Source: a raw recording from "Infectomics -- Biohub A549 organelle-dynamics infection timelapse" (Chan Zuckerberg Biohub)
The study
An imaging collection of live A549 human lung adenocarcinoma cells carrying fluorescent organelle reporters, filmed with and without flavivirus infection on Mantis, a combined label-free and light-sheet microscope.

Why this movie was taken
It is one of many routine fields, not chosen for what it shows, and may be uneventful. Cells in well A2 received Zika virus at MOI 5; uninfected fields from well A1 are the comparison. Top panel: light-sheet fluorescence, green = SEC61B (endoplasmic reticulum), magenta = mCherry viral infection sensor. From general knowledge, not the record, sensors of this kind are anchored in the endoplasmic reticulum and move into the nucleus once the viral protease cuts them. Bottom panel: label-free phase of the same field, one plane. 66 frames, 30 min apart, 3.5 h to 36 h after infection (the archive's 'hours post perturbation' taken as the first frame); 0.186 µm per pixel. Fluorescence is a projection that may not span the cells' whole depth, shown with gamma 0.7 and fixed contrast; the brightest parts can saturate. Bleaching, drift and focus are uncorrected. Fields of one well may overlap.

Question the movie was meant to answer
Do the endoplasmic reticulum, the sensor signal and cell shape change over time after Zika virus is added, and if so when and in which cells?

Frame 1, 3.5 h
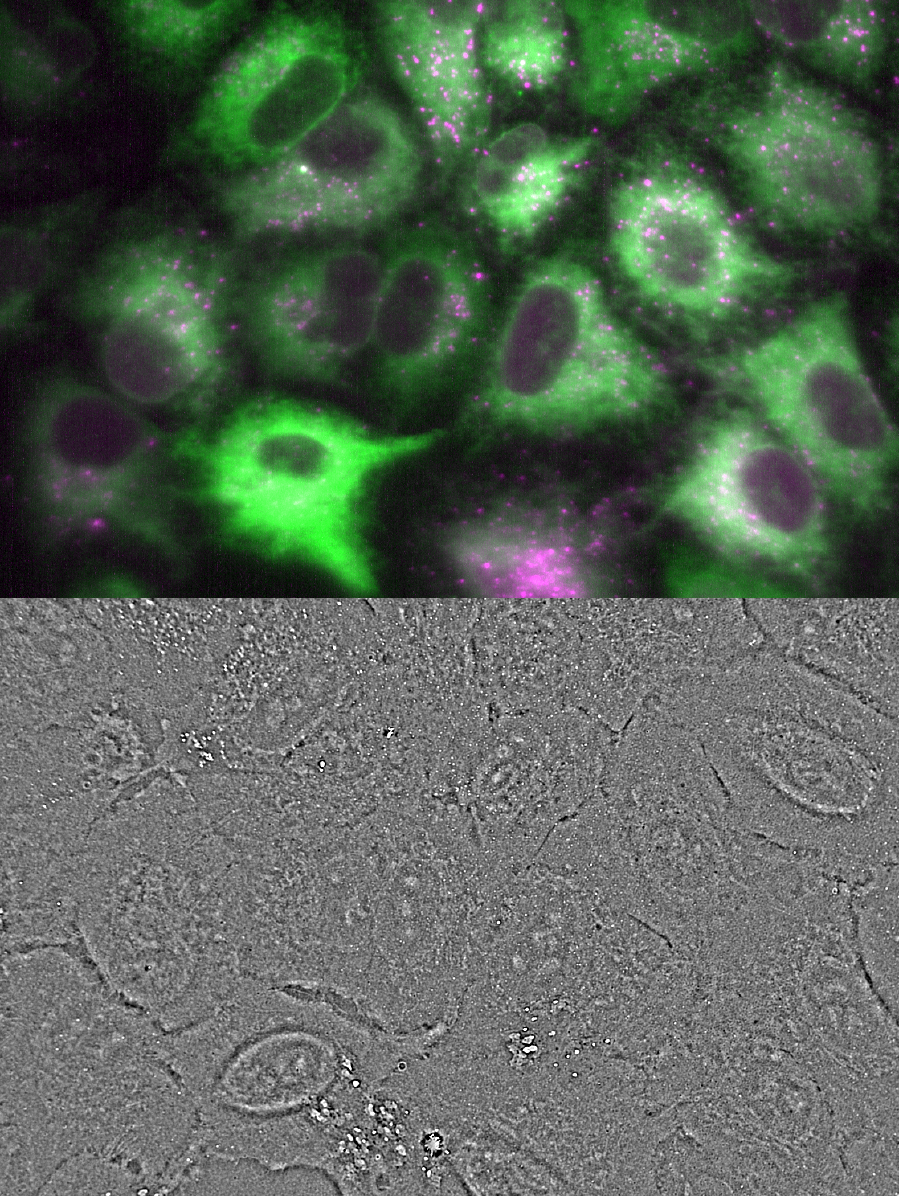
These A549 cells form a flat epithelial-like sheet. Their endoplasmic reticulum (ER) makes membrane and secreted proteins, with SEC61B sitting in the translocon through which new chains enter. Zika virus depends on this organelle: its RNA is translated there into one polyprotein, which the viral NS2B-NS3 protease helps cut, and in other studies it remodels ER membranes into replication compartments (PMC10754076). The experiment asks when that takeover becomes visible, through ER reorganisation, protease-driven movement of the sensor into nuclei, or changes in cell shape.

At 3.5 h the cells show no clear sign of takeover. SEC61B fills the cytoplasm, densest around the nucleus, and outlines dark, smooth oval nuclei. Its level varies greatly between cells, probably from uneven reporter expression; the brightest cell, with tapering extensions, may also be thicker. The sensor lies mostly in cytoplasmic puncta, many beside the nucleus, rather than in an even ER pattern; these may be lysosomes holding acid-resistant mCherry, or aggregates. Uninfected cells of the same line carry similar puncta, so they are not a sign of infection. Several nuclei already carry a faint sensor signal, which could be background or uncut leakage, so only a later rise above this baseline would suggest cleavage. Phase shows spread cells with intact borders and no widespread rounding. Refractile granules gather around the bright upper-left cell, perhaps lipid droplets or vesicles; the coarse speckle near the brightest cell is a fixed optical mark, not part of any cell.

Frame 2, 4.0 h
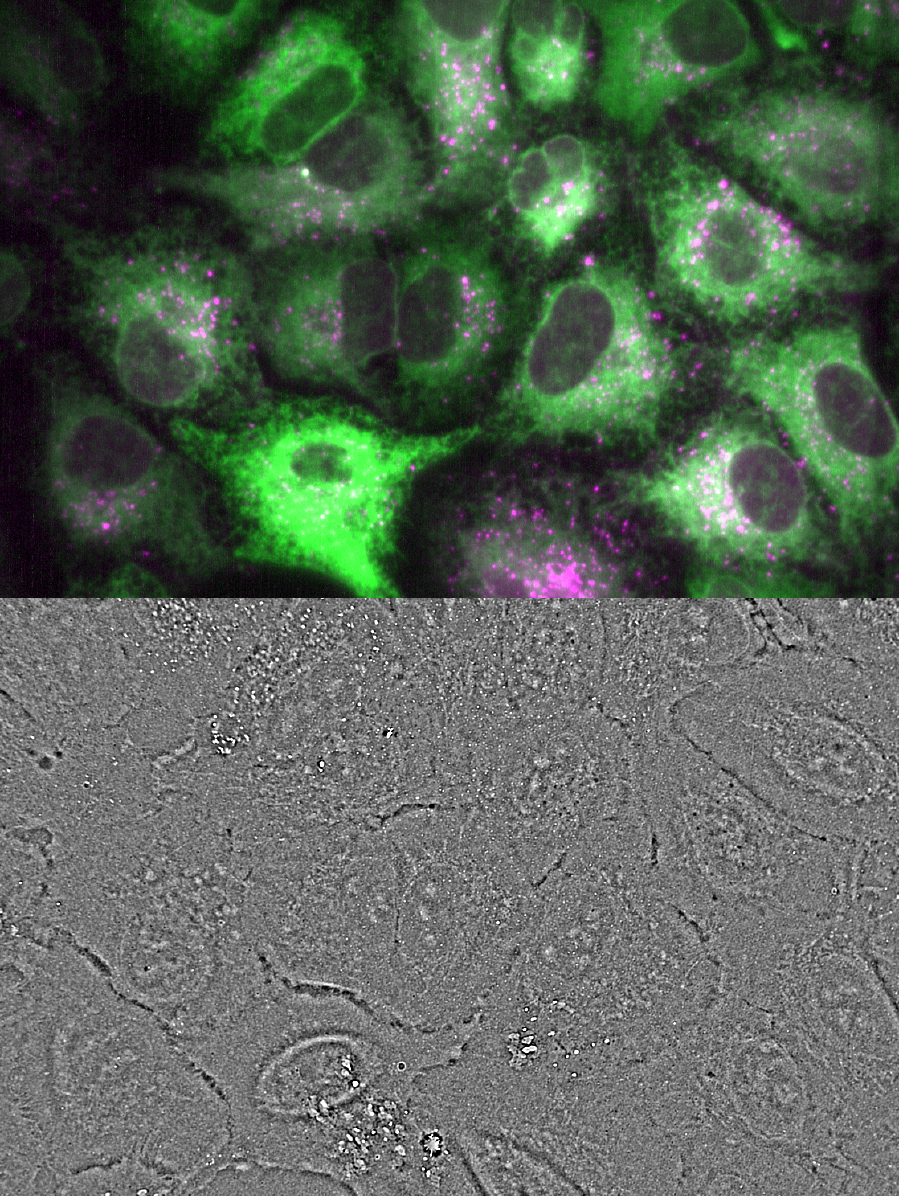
The cells keep their ER organisation and show no sign of viral takeover half an hour on. Sharper focus now resolves SEC61B as dense perinuclear membrane that opens into a fine tubular mesh toward the cell edges and continues into a thin rim, the nuclear envelope. One cell has a SEC61B line across its nucleus, probably a fold of that envelope. Not all nuclei are the smooth ovals I described: a small cell has a two-lobed nucleus or two touching nuclei.

The sensor puncta look brighter and more numerous, but better focus could explain this, and they remain cytoplasmic. The nuclei show no rise in sensor signal, so there is no evidence of protease cleavage. In other studies flavivirus proteins are still scarce this early, so entry and first translation could be under way unseen. Phase shows neighbours still spread, with small border shifts consistent with ordinary motility.

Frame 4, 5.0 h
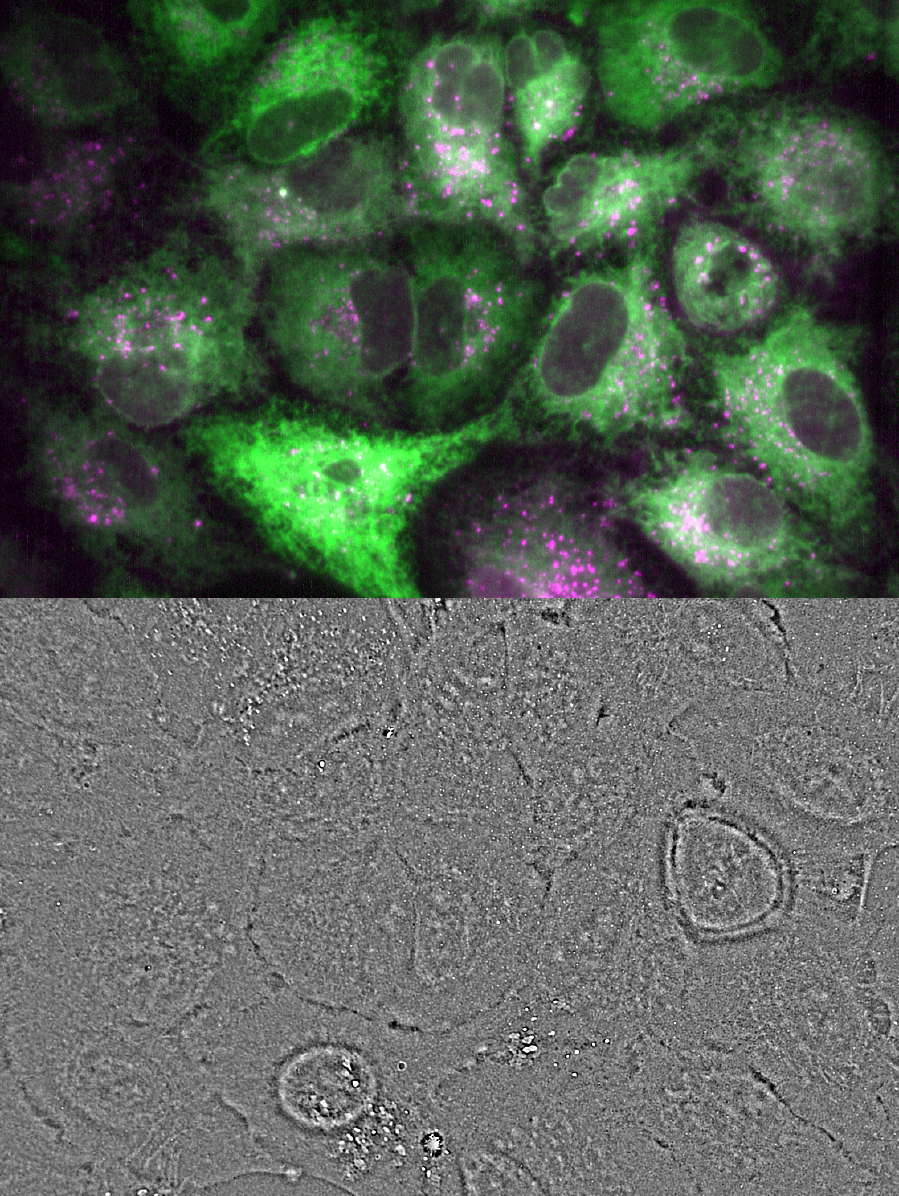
One cell at the right of the sheet is rounding up, most likely to divide. At 4.5 h it was still spread, with sensor puncta ringing an oval nucleus. By 5.0 h it has pulled in its edges, phase shows a thick refractile border, and fine strands toward its right-hand neighbour may be retraction fibres. SEC61B now surrounds a small, irregular dark centre instead of outlining a smooth nucleus. This fits prometaphase: the nuclear envelope breaks down into the ER, which is excluded from the condensing chromosomes while cortical tension rounds the cell. Early death is possible, but the cell shows no blebbing.

In the brightest cell, the SEC61B-poor nuclear area has shrunk and a phase outline there has become rounder, while its arms remain spread; the nuclear region may be rising, or another cell may lie over it.

Lobed nuclei are now clear in at least three cells, so this is not one oddity. No nucleus gains sensor signal, so protease activity remains undetected.

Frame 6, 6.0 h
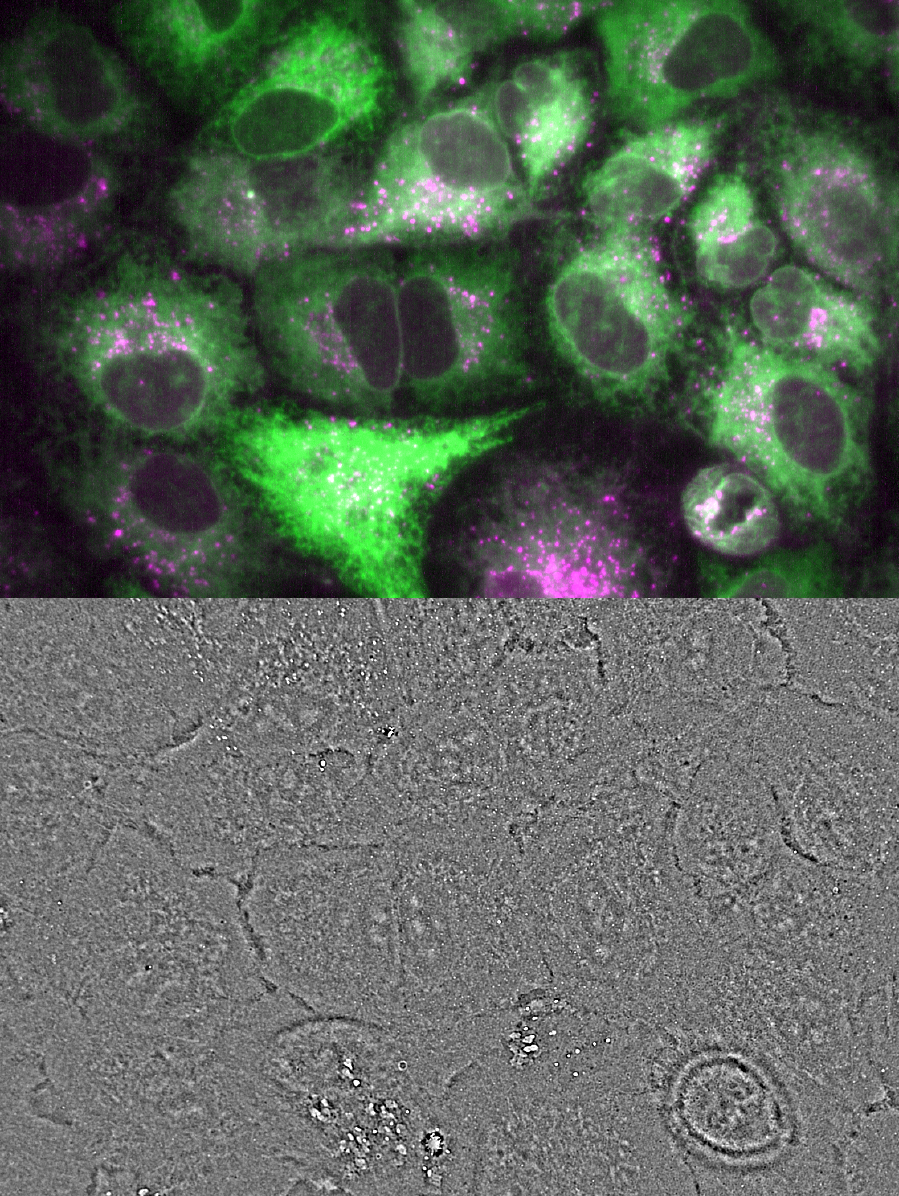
The rounded cell has divided, confirming that it was in mitosis rather than dying. By 5.5 h it had become two small, compact daughters. By 6.0 h both are spreading and have lost the refractile phase border, and SEC61B outlines a lobed nucleus in each as ER membrane rebuilds the envelope around decondensing chromosomes. Sensor puncta lie beside both new nuclei, so both daughters inherited these compartments.

The lobes help explain the other lobed nuclei: two upper cells lobed at 5.0 h now have smoother, rounder nuclei, so some probably also came from recent divisions.

A second cell, at lower right, was spread with an oval nucleus at 5.5 h and is now round. SEC61B surrounds an irregular dark band, probably chromosomes in prometaphase or metaphase, with puncta gathered on either side.

The brightest cell stays spread while its round phase outline fades, so it is not following this mitotic course. No nucleus clearly gains sensor, and continued division shows no evident early viral block.

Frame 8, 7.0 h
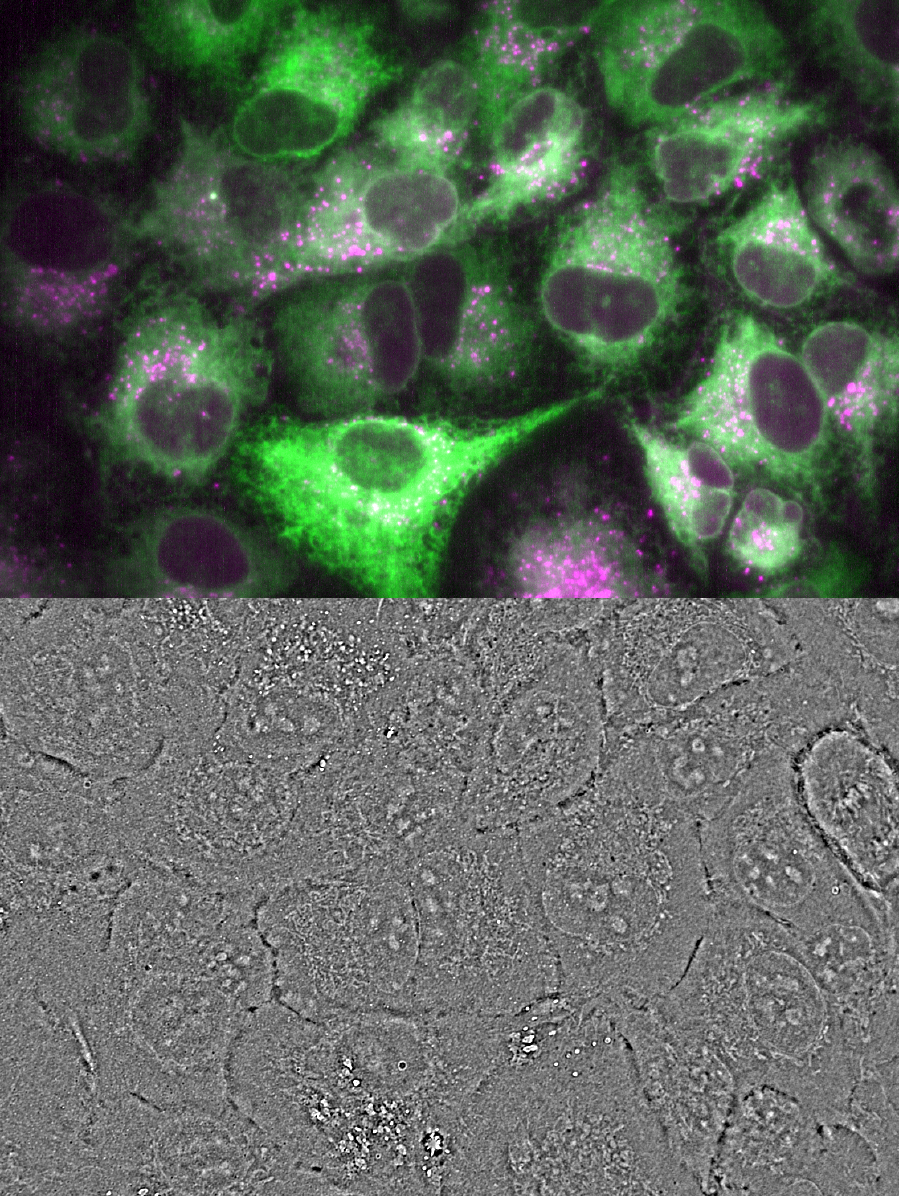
The second mitotic cell has also completed division. By 6.5 h it was two round daughters with sensor puncta clustered centrally in each. By 7.0 h one is spreading and SEC61B encloses lobed nuclei in both, so envelope rebuilding is again fast. The first pair's nuclei have meanwhile smoothed toward single ovals, supporting lobing as a passing post-mitotic stage.

Division is not the only source of lobes, however: the central-right cell's oval nucleus became indented without any rounding, perhaps through cytoskeletal pressure or envelope folding.

A third cell, at the upper right edge, was spread at 6.5 h and now has a thick refractile border. Its ER surrounds an irregular dark centre, and parallel bands in phase suggest chromosomes in metaphase or early anaphase.

The brightest cell again shows an oval nucleus, so its earlier apparent shrinkage was probably nuclear movement or overlying ER, not nuclear loss. No nucleus clearly gains sensor above baseline, so protease activity remains undetected.

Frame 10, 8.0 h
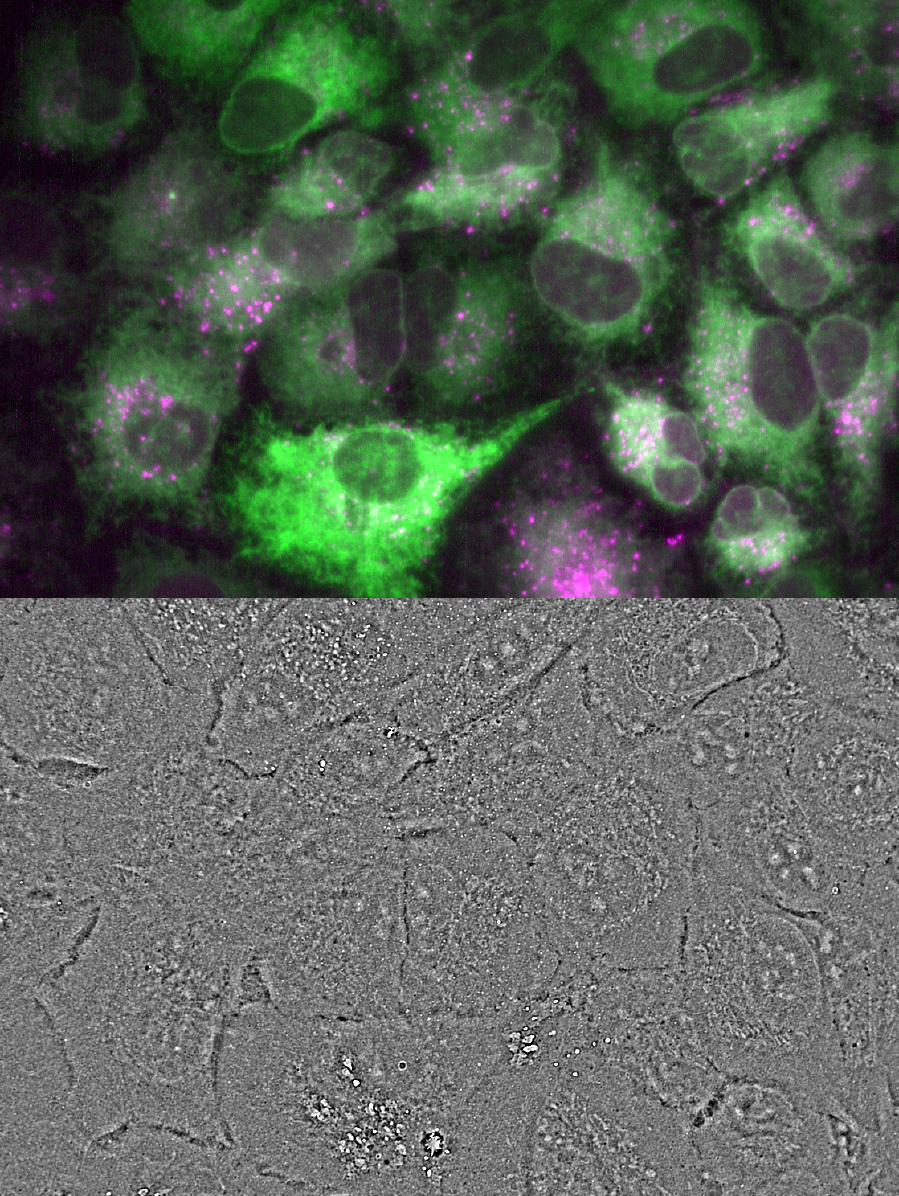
The third mitotic cell leaves mitosis quickly. At 7.5 h it has lost its thick phase border and SEC61B encloses a small, compact nucleus; by 8.0 h the cell is flattening. This supports the anaphase reading, with envelope rebuilding following within half an hour. Only one daughter is evident, so its sister probably lies beyond the field edge.

The central-right nucleus loses its deep indentation and returns to a smooth oval without dividing. Its earlier bend was therefore reversible, consistent with passing mechanical pressure. By contrast, both daughters of the second division keep lobed nuclei about 1.5 h after separating, so smoothing is slower here than in the first pair; uneven chromosome regrouping is one possible cause. An upper-right nucleus becomes more distinctly lobed without rounding up, again showing that lobes alone do not prove recent division.

The ER remains perinuclear and continuous toward the cell edges, although softer focus hides some mesh. Sensor stays mainly punctate, with no convincing nuclear rise, so takeover remains undetected.

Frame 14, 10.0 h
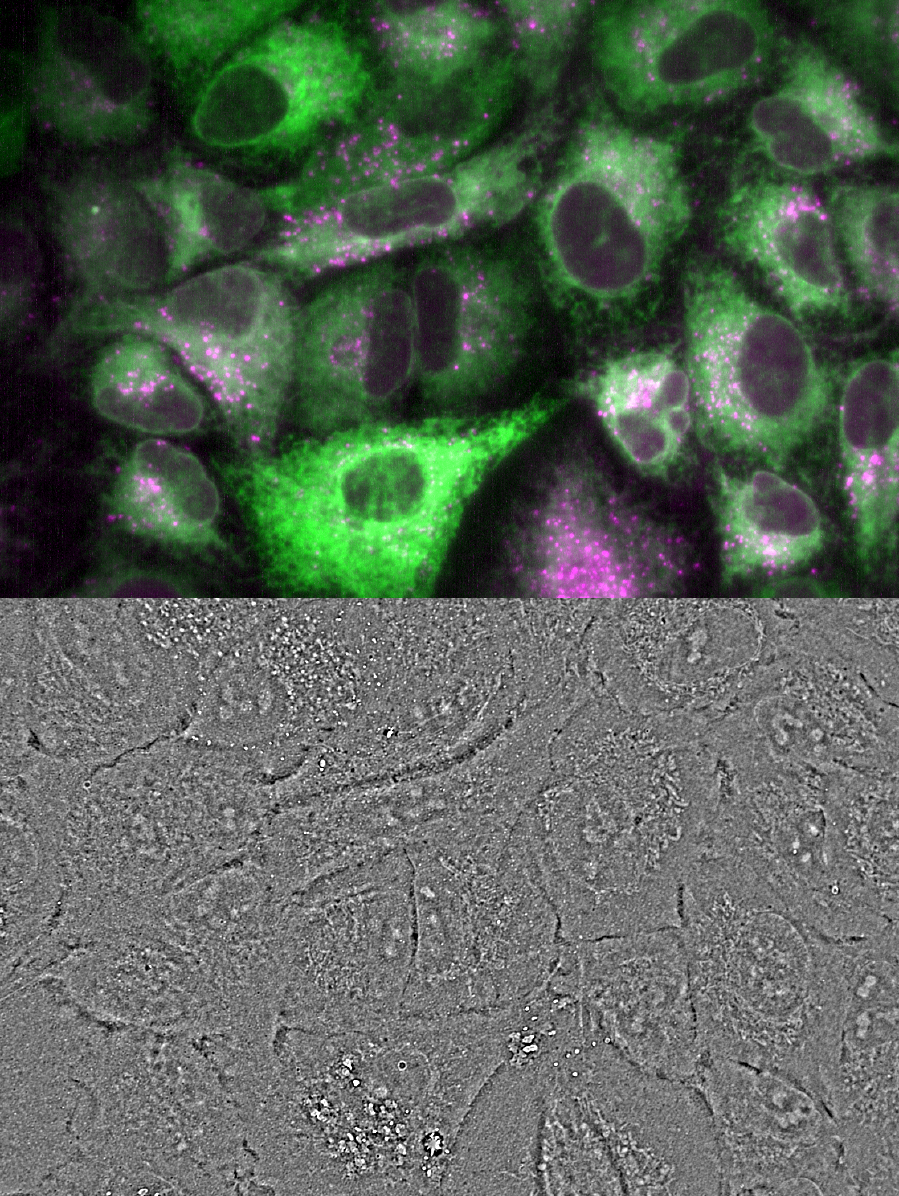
A fourth cell, at lower left, completes division, so at least some cells in this well still pass through mitosis 9 to 10 h after virus was added. It is spread at 8.5 h with sensor puncta ringing its nucleus, then by 9.0 h has rounded behind a thick phase border with SEC61B excluded from its centre. By 9.5 h it is two compact daughters with ruffled or blebbing edges, as cortical tension relaxes. By 10.0 h both are spreading, with nuclear envelopes and puncta beside their nuclei.

The second division's daughters now diverge: one nucleus has smoothed to an indented oval, while its sister keeps several separate-looking lobes, one very small. That persistence makes lagging or missegregated chromosomes more likely than delayed smoothing, though lobes joined out of view remain possible.

The upper central cell elongates and its nucleus narrows with it, consistent with migration or stretching between neighbours. Sensor remains punctate with no clear nuclear gain, and the ER shows no widespread reorganisation.

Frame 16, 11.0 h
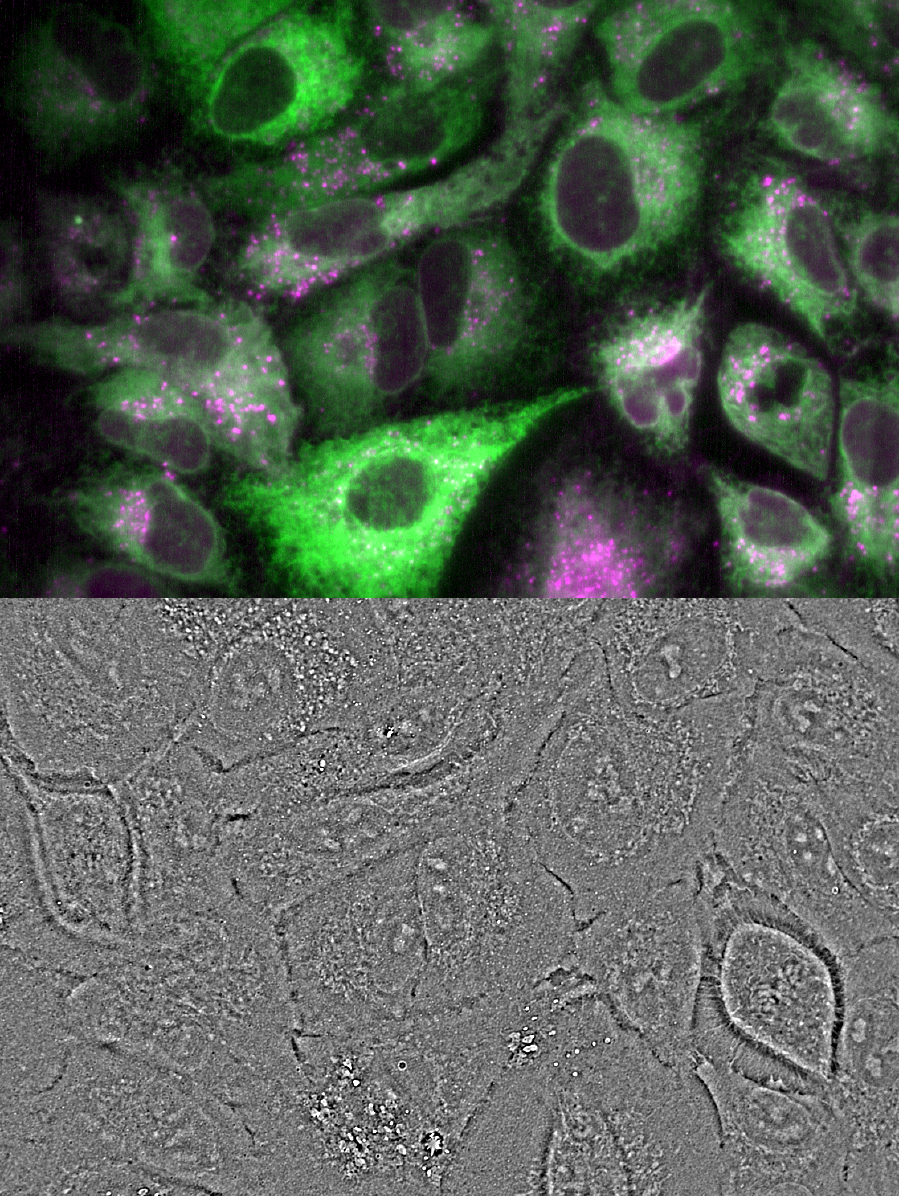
Two more cells enter mitosis together, so division continues 11 h after virus was added. The large right-hand cell still has an enclosed oval nucleus at 10.5 h, crossed by a faint SEC61B line that may be an envelope fold. By 11.0 h it has drawn in behind a refractile border, leaving dense radial retraction fibres that probably mark its former adhesions. Its ER encircles an irregular dark centre, with sensor puncta around it, fitting prometaphase. A dim cell at the left edge rounds similarly, with SEC61B excluded from an irregular central patch.

In the right-hand cell, the chromosome region is darker in sensor than its nucleus was before. The baseline nuclear signal therefore probably includes a diffusible pool that disperses when the envelope opens, rather than chromatin-bound protein.

The abnormal daughter stays multilobed, supporting missegregation. Sensor looks stronger over its lobes, but the adjacent bright puncta could overlap them, so this is not convincing cleavage. Other nuclei remain near baseline.

